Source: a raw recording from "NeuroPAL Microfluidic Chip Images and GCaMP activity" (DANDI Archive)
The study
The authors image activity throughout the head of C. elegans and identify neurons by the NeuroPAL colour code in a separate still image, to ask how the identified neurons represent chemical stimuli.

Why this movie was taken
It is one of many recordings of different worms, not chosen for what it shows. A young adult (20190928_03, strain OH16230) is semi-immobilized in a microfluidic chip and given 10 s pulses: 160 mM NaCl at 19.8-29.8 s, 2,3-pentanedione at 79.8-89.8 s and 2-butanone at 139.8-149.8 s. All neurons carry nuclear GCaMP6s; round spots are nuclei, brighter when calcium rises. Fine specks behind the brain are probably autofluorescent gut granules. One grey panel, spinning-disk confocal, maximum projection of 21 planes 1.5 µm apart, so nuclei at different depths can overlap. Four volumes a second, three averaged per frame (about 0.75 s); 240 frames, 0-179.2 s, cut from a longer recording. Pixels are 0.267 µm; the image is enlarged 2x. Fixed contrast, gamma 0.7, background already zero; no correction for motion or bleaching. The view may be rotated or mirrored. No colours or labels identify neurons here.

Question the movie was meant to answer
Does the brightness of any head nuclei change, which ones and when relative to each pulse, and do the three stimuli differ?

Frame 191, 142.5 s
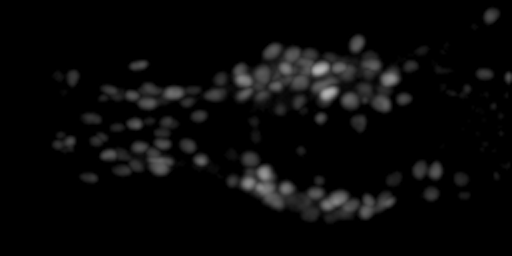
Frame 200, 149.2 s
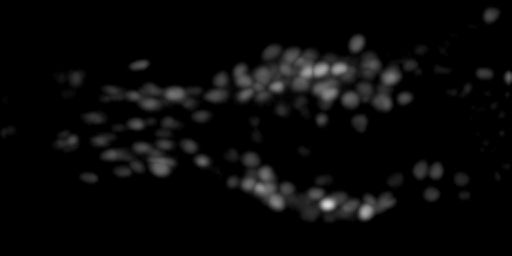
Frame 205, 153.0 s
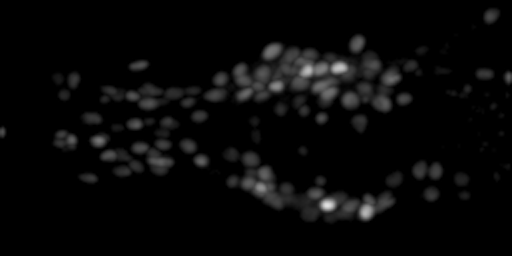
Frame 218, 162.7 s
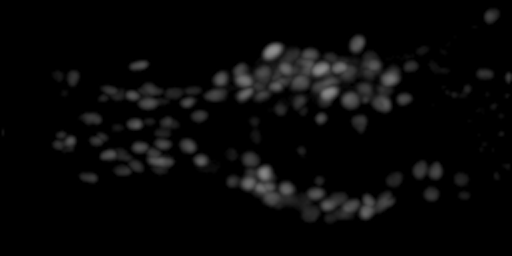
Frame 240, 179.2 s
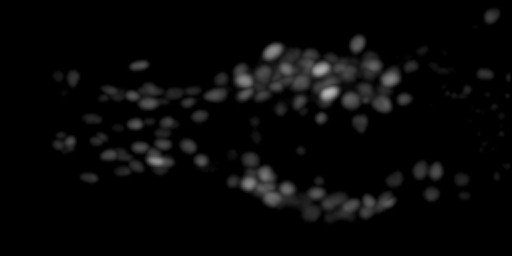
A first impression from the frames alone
One neuron falls at butanone onset and rises at butanone removal, but shows no matching rebound after pentanedione. Seen: this neuron is high at 138.0 s, falls within about 2-3 s of butanone onset, brightens again from about 150.7 s (within about 1 s of removal), and stays high to 179.2 s. It also fell at pentanedione onset, but was still dim at 93.0-98.2 s and climbed only slowly later. Its rise at butanone removal begins while the trailing-string and flanking neurons are still active, so it is not simply the return of the opposing network state. From other work, fall on odour and rise on removal is the AWC polarity, and the AWC-ON cell senses butanone. Inference: this could be an odour-OFF neuron or a close follower of one. Against this, it also climbs and falls without any stimulus (fall from about 15 s), so a single trial may be chance.

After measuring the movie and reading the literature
Odour-removal neuron rebounds after one odour only
One worm head neuron goes quiet when either of two smells arrives, wakes within about two seconds when butanone is taken away, but stays quiet for more than 20 seconds after pentanedione; two of five other worms clearly show such a cell and a third probably does, though its identity is not known.

Some worm sensory neurons are active at rest, go quiet when an odour arrives and become active when it leaves. The first reader picked a nucleus at the front outer edge of the upper ganglion that seemed to do this for butanone but not pentanedione.

What could not be tested comes first: the nucleus's identity, its 3D trace, buffer-only switches, repeat pulses and odour dose. This worm gives one trial per odour.

The observation holds. The nucleus falls at both odour onsets, is half recovered 1.7 s after butanone removal, and after pentanedione stays low, starting to climb only 25-30 s later. Its pixels move together, its centroid is steady, and none of eight other nuclei measured falls and rebounds with it. Seven state-type nuclei return much later, 9-14 s after butanone removal. Against it, the cell has an unstimulated rise and fall of similar size, and its salt response cannot be read.

Other worms help, within limits. A cell passing the same strict test at every threshold occurs in 2 of 5 other movies, one of them with butanone given first. A third movie has a probable case that was already dim before butanone. Two have none. Random pairs of windows give a hit in 1-6%. In two of these worms the same cells do rebound after salt, so the missing pentanedione rebound is not a general inability. A reverse cell, prompt after pentanedione and slow after butanone, is steady in one worm, oscillating in another and loose in a third. Both types appear in one worm of six, and another worm has the butanone type on both sides, which speaks against a fixed reciprocal pair.

The best reading is an OFF sensory neuron, most likely AWC (about 65%, inferred from polarity, position and known odour preferences). AWB, ASE or a follower remains possible. The reader's step from 'rebounds after butanone' to 'AWC-ON' is weak: AWC-ON recovers slowly from strong butanone, so the fast-recovering cell might be AWC-OFF. Dose and identity would decide; I call it even.

Projection and three-volume averaging limit timing and spoil the lower partner, but do not produce the result in this isolated nucleus.

Novelty is limited. The nearest paper opened, PMC4935464, already shows AWC-ON suppression, rebound and dose-dependent slow recovery for butanone. Another cites the source study for both AWC cells responding to these two odours. The source could not be opened. What remains is that two odours given to one cell are separated by recovery rather than onset; I did not find that in the passages read. The mechanism is untested.

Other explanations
1) Another sensory OFF neuron or a driven follower (AWB and ASE also respond to benzaldehyde removal, PMC4577979): about 25%; made likelier by salt responses and the same-type cells on both sides of other3. 2) Chance or spontaneous change: about 5%. For: one trial, spontaneous events of similar size. Against: three stimulus-aligned edges here and strict recurrence in 2 of 5 worms, with a 1-6% chance rate per movie. 3) Network-state return: under 3%; state nuclei half-return 9-14 s after butanone removal, this cell 1.7 s, correlation 0.05 with the one compared. 4) Drift, bleaching, projection or averaging artefact: under 2%; see the footprint and centroid checks in a check. Averaging to 0.75 s blurs latency but cannot make or remove a 25 s suppression. Projection overlap does affect the lower partner, where a second nucleus at (277,203) rises in butanone, so nothing is claimed from it. Excerpting: activity before this clip is unseen. 5) Stimulus order: argued against by other4 only (butanone first, pentanedione last).

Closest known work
Nearest opened: PMC4935464 (passages). AWC-ON calcium falls with butanone, overshoots on removal at 11 nM-11 uM and recovers slowly above that. Same polarity and both recovery modes; differs in following one identified cell and one odour, without pentanedione. What is left as new: fast recovery from one odour and slow from another within one unidentified cell. Others opened in passages: PMC12324235 (hexanol and isoamyl alcohol act on both AWCs; cites the source for both responding to butanone and pentanedione); PMC13690342 (1-octanol lowers both AWCs, rebound on withdrawal); PMC6692327 (butanone by AWC-ON, pentanedione by AWC-OFF); PMC8045692 (pentanedione low AWC-OFF, intermediate AWA and AWC); PMC4577979 (ASE and AWB respond to benzaldehyde removal). Not openable: PMC10494711, and PMC9995077, tried from memory for Lin et al. 2023.

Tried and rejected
Clean reverse partner in this movie: rejected; (271,197) recovers 33% by 2-7 s after pentanedione and is contaminated by (277,203). Reverse partner in other3: rejected; the lower cell shows no pentanedione rebound and is butanone-type itself. Butanone-type cell in other5 and other6: not found at any threshold; other5's nine simple butanone hits fail the strict test and were taken as state activity. Other4 reverse cell (207,130): rebound 0.46, not passed. Half-fall latency as a sign of odour strength: uninformative at 0.75 s and confounded with order. Simple fall-and-rebound null reached 5 hits in one other2 window, so single hits in that test are weak. Strict-test false blobs in random pairs: 1.2, 2.6, 1.6, 5.0, 5.8 and 4.4% by movie, with up to 7 blobs in one pair.

